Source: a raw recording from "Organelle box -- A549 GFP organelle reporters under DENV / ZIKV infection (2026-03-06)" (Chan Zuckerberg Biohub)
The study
Live A549 human lung adenocarcinoma cells, each well carrying one GFP-tagged organelle marker (MAP4, TOMM70, VPS35, ATG101, ATP1B3 or PEX3), were imaged in 3D every 6 hours by spinning-disk confocal under four conditions: two uninfected wells, Dengue virus and Zika virus. The collection allows organelle appearance to be compared across conditions. This marker has 17 uninfected, 9 Dengue and 8 Zika fields; fields of one well may overlap and are not independent replicates.

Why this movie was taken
It is one uninfected control field, well B4, not chosen for what it shows. Left panel: GFP-tagged ATG101, a marker for autophagosome formation sites, as a maximum projection that may not span the cells' whole depth. Right panel: label-free phase of the same field, one plane. Scale 0.353 µm per pixel. Only 4 frames, at 0, 6, 12 and 18 h after the first frame, so cells can move, divide or detach unseen between frames. Fluorescence is reduced in size and shown with gamma 0.7 and fixed contrast; the brightest parts can saturate. Bleaching, drift and focus are uncorrected. Virtual-stain channels are not shown.

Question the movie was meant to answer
In uninfected cells, how are the ATG101 signal and the cells' shape, number and arrangement at each time point, and do they change over 18 h?

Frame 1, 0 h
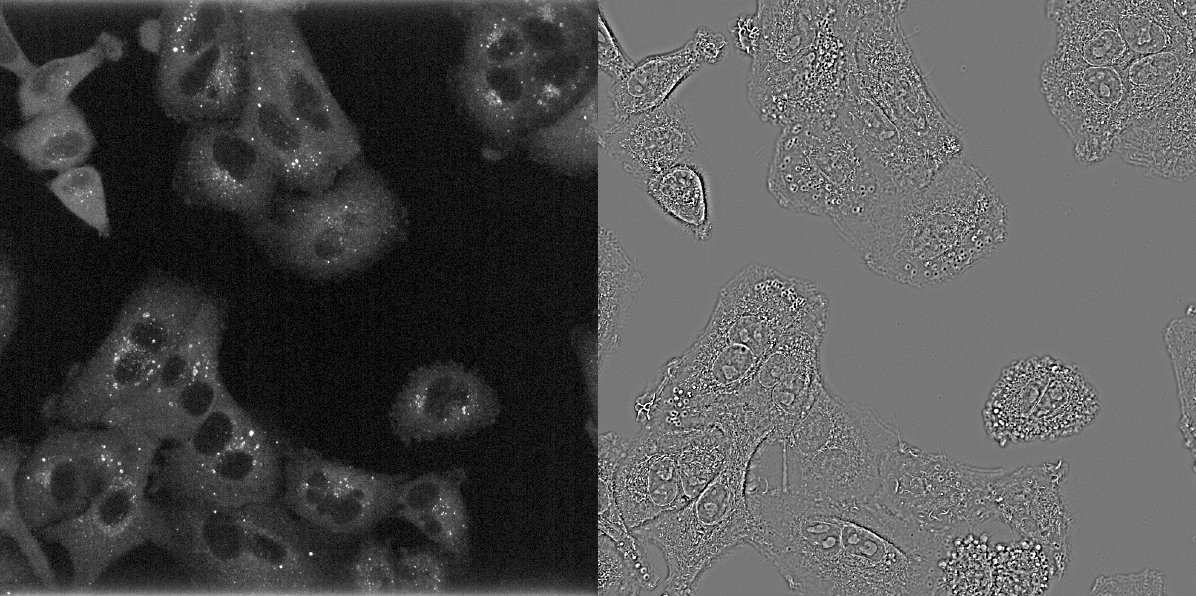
These A549 cells are running basal autophagy, the steady packaging of worn cytoplasm into autophagosomes for lysosomal breakdown. ATG101 belongs to the ULK1 complex, with ULK1, ATG13 and FIP200, and helps stabilise ATG13. From other work, the complex is mostly dispersed in the cytosol of fed cells, and gathers transiently into puncta near the ER where autophagosomes begin, most strongly when starvation relieves mTORC1 inhibition. This uninfected field gives the baseline against which Dengue and Zika effects can be judged.

At 0 h most ATG101-GFP is diffuse in the cytoplasm and weak over the nuclei, while nearly every cell also carries puncta, often clustered beside the nucleus. Some are probably initiation sites, but the larger, brighter ones could be tagged-protein aggregates or autofluorescent lysosomal material; puncta alone do not measure autophagic flux. Small, compact cells have about three times the diffuse signal of the flat island cells. They probably express more ATG101-GFP, although very thin cytoplasm can also look dim; a maximum projection does not add signal up through a thick cell.

The cells form spread epithelial islands separated by bare substrate, so they have room to migrate and grow. Most are flat with clear nuclei and nucleoli, and several nuclei lie close together, in binucleate cells or in neighbours with unresolved borders. A lone cell and one at the lower edge are packed with granules or vesicles, possibly lipid droplets or stress-related vacuoles, so even uninfected cells vary.

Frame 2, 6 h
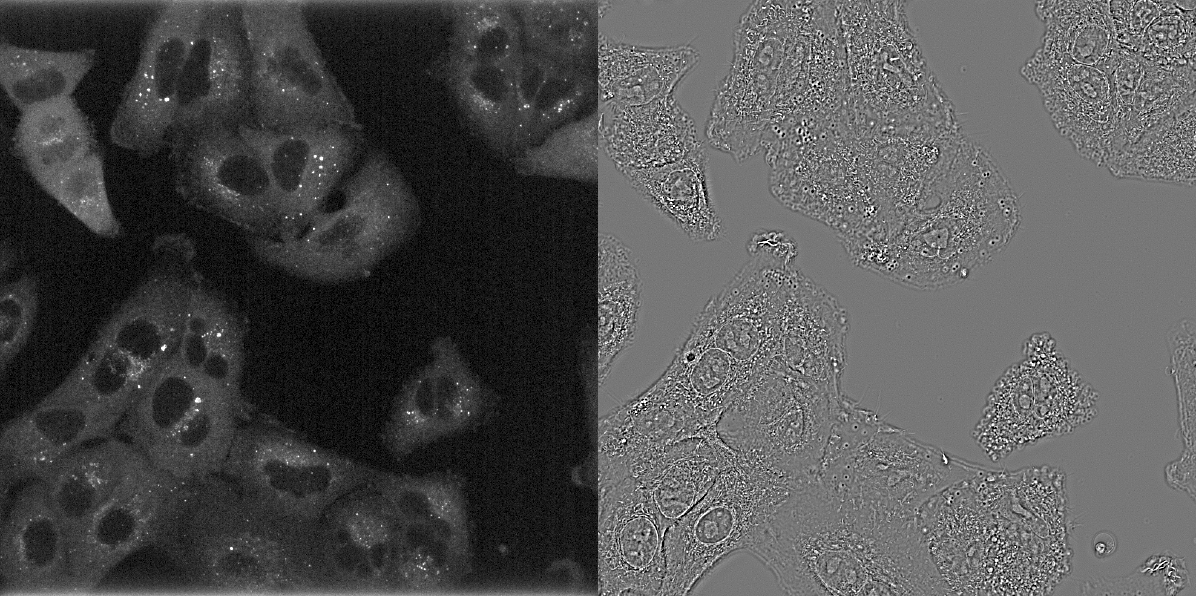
Over these 6 h the islands have kept crawling and spreading, so cells now cover about 68% of the field, up from 61%, while ATG101 keeps much the same distribution. The lower island now pushes a thin, ruffled protrusion into the gap. Its tip carries only about a third of the ATG101 signal of the cell body, as expected of a very thin edge, probably driven by actin. The lone granular cell has changed from oval to tapered, so it is still attached and motile, which argues against advanced death. The other granular cell, at the lower edge, appears to have flattened into the island and lost its coarse beaded look, so that state was probably reversible. No mitosis is caught, although divisions could have passed unseen.

ATG101 remains mainly cytosolic, with no field-wide shift into puncta that would suggest an abrupt starvation response. Its spots have rearranged: some cells carry a few large, bright ones, while others hold fine, string-like clusters beside or between nuclei. One bright compact cell that showed a single nuclear profile now shows two, with such a cluster between them, which could be a lobed nucleus turning into view or a nuclear division without cell separation. Initiation sites usually last minutes (about 3 min for ATG13, PMC7138195), so these are probably not the same sites seen at 0 h. The fine clusters could reflect membranes or lysosomes gathered near the centrosome; the large spots could still be aggregates. The compact cells remain brightest, most simply explained by higher expression.

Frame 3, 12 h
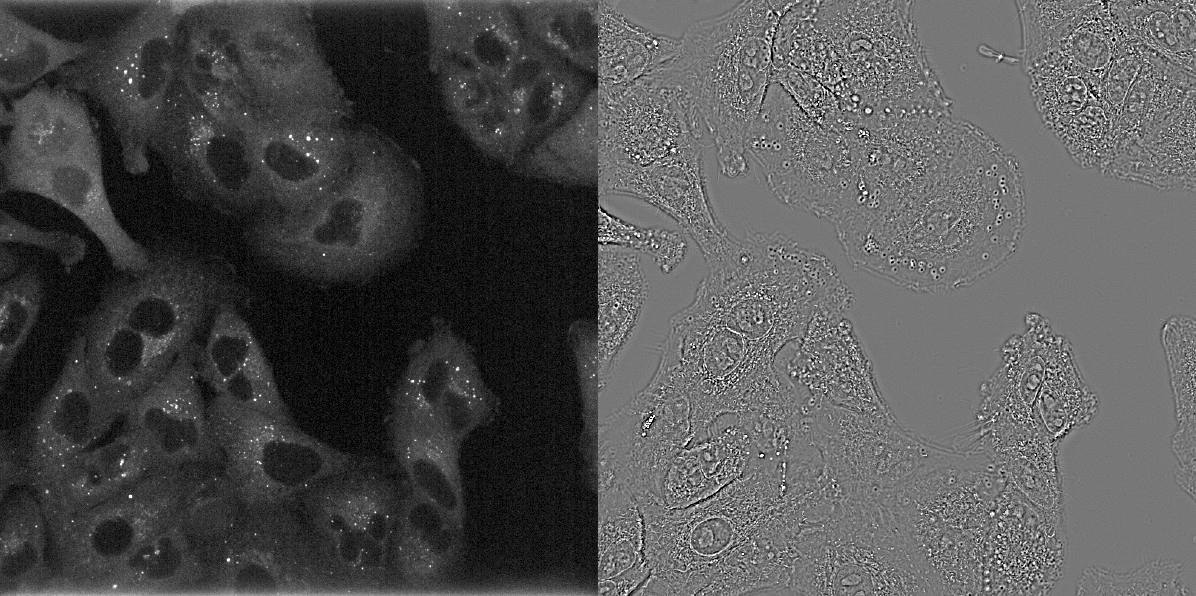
The islands are beginning to join as cells extend and migrate into the gaps, while ATG101 shows no coordinated change. One bright compact cell at the left has stretched a long process down to the lower island, seemingly touching it. That island's narrow ruffled tip has given way to a broad, thin lamella, so the protrusion was transient. The formerly lone granular cell now abuts island cells, probably because both sides moved. Thin processes elsewhere could be protrusions or retracting tails. No mitosis is caught, and cells crossing the field's edges make a change in count hard to read as growth.

ATG101-GFP stays mostly cytosolic. In what looks like the same binucleate cell, the cluster between the nuclei persists but is finer and smoother, while some large foci nearby are gone and neighbours carry scattered small spots. A persistent juxtanuclear patch fits an organelle-rich region better than one long-lived initiation site, though focus may contribute to its softer look.

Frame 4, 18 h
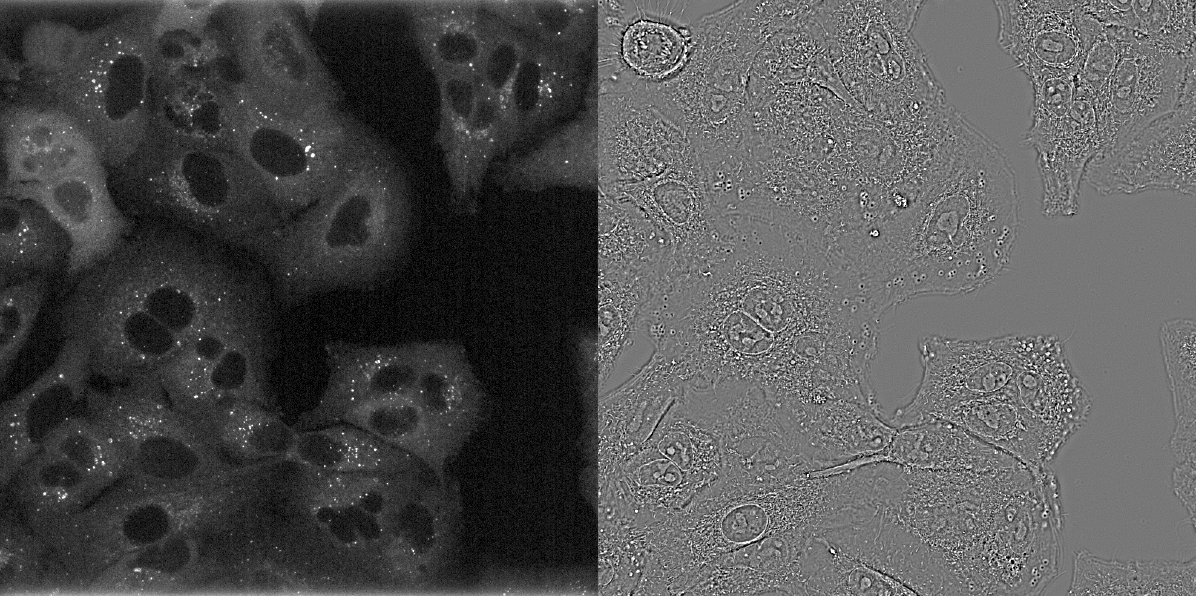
The islands have now joined on the left, with cells covering about 82% of the field, up from 75%, and one cell has probably entered mitosis. At the upper left, a flat cell that had a clear nuclear void and puncta at 12 h is replaced by a rounded one about 25 µm across, anchored by radiating retraction fibres. Its ATG101-GFP is smooth, with no clear nuclear void and no bright puncta, as expected once the nuclear envelope opens. In other work, ATG13 puncta are repressed in mitosis (PMC7138195) and ULK1 and ATG13 are diffuse (PMC7282624), though whether flux stops is disputed. Early death is less likely but possible: a rounded cell in another uninfected well stayed full of puncta before breaking up. Chromosomes are unlabelled, and the projection may miss part of a tall cell.

Two neighbouring cells may also come from a division since 12 h. Near where one large-nucleus cell lay at the lower island's edge, two cells with clearly smaller nuclei meet at a narrow, refractile waist, ATG101 puncta on their far sides. However, an equally large nucleus now lies about 44 µm further into the island, so the original cell could have moved there while others crowded in.

The binucleate cell has spread a broad, ATG101-poor lamella toward the upper island, and the bright cell's long process has shortened and widened. The granular cells have flattened into a wider group, further evidence against their dying.

ATG101 stays mainly cytosolic, without a coordinated rise in puncta per cell area. The binucleate cell's juxtanuclear patch has dispersed into scattered spots as its nuclei moved face to face, so it depended on how the cell was organised. Basal autophagy shows no visible change, but flux remains unmeasured.

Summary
These A549 cells show the ATG101 pattern expected of basal autophagy while migrating and remodelling their epithelial islands. From other work, ATG101 stabilises ATG13 in the ULK1 complex, which is mostly cytosolic in fed cells and gathers briefly where autophagosomes begin. At all four time points, ATG101-GFP is mainly cytosolic and weak over nuclei, with varied puncta that are often juxtanuclear. Their size and arrangement differ between frames, but bright puncta stay near 0.8 to 1 per 100 µm² of cell area, without a coordinated shift, although 6 h gaps miss the minutes-long life of typical initiation sites.

At 0 h, islands are separated by bare substrate. By 6 h, the lower island extends a ruffled protrusion; by 12 h, a broad lamella replaces it, a bright cell reaches toward that island, and the formerly lone granular cell abuts other cells. By 18 h, the left-hand islands have joined, while open substrate remains on the right. A rounded, probably mitotic cell and a possible daughter pair suggest proliferation, but neither mitosis nor division is directly confirmed.

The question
The movie answers this partly. All four frames show mainly diffuse ATG101 with variable puncta and persistent differences between cells, but no evident field-wide redistribution. The typical diffuse signal falls by about a fifth over 18 h, which could reflect flattening, bleaching or focus as well as less protein. Cell shape and arrangement clearly change: cells cover about 61% of the field at 0 h, 68% at 6 h, 75% at 12 h and 82% at 18 h, as separate islands extend protrusions, approach one another and join on the left. Three other uninfected fields also filled in. Cell number is unresolved because borders are unclear, some cells are multinucleate and cells cross the field edge; coverage can rise by spreading and migration as well as division. Without a flux assay, stable autophagy activity cannot be established, and one field cannot represent all uninfected cells.

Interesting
1. The bright cells at the upper left stay two to three times brighter than flat neighbours after spreading at 12 and 18 h, while the very thick rounded cell at 18 h is not the brightest. This favours higher ATG101-GFP expression over thickness. Confidence is moderate; full 3D intensity measurements and ATG101 immunostaining could test it, including whether expression alters puncta.

2. Several cells contain paired, multiple or lobed nuclei, including the binucleate cell followed to 18 h; one bright cell goes from one nuclear profile at 0 h to two at 6 h and several around a central ATG101 cluster at 18 h. Failed cytokinesis or abnormal chromosome segregation could produce these, and cell counts would then differ from nuclear counts. Confidence is high for multiple nuclear profiles, low for cause. Membrane and DNA labels with imaging every few minutes could resolve it.

3. The strongly granular cells at 0 h look flatter and less granular later, the one at the lower edge already by 6 h and the lone one gradually to 18 h, which could reflect recovery from stress or turnover of droplets or vesicles. Confidence is moderate for the change and low for an autophagic role. Lipid-droplet and lysosome dyes, with LC3 flux measured with and without bafilomycin, could test this.

4. The rounded cell at 18 h has smooth ATG101-GFP with no bright puncta, which fits the reported loss of ATG13 puncta in mitosis (PMC7138195). Confidence is moderate for mitosis and low for repressed initiation, because one cell is seen once and the projection may not span it. A DNA label with full-depth imaging every minute could test it.

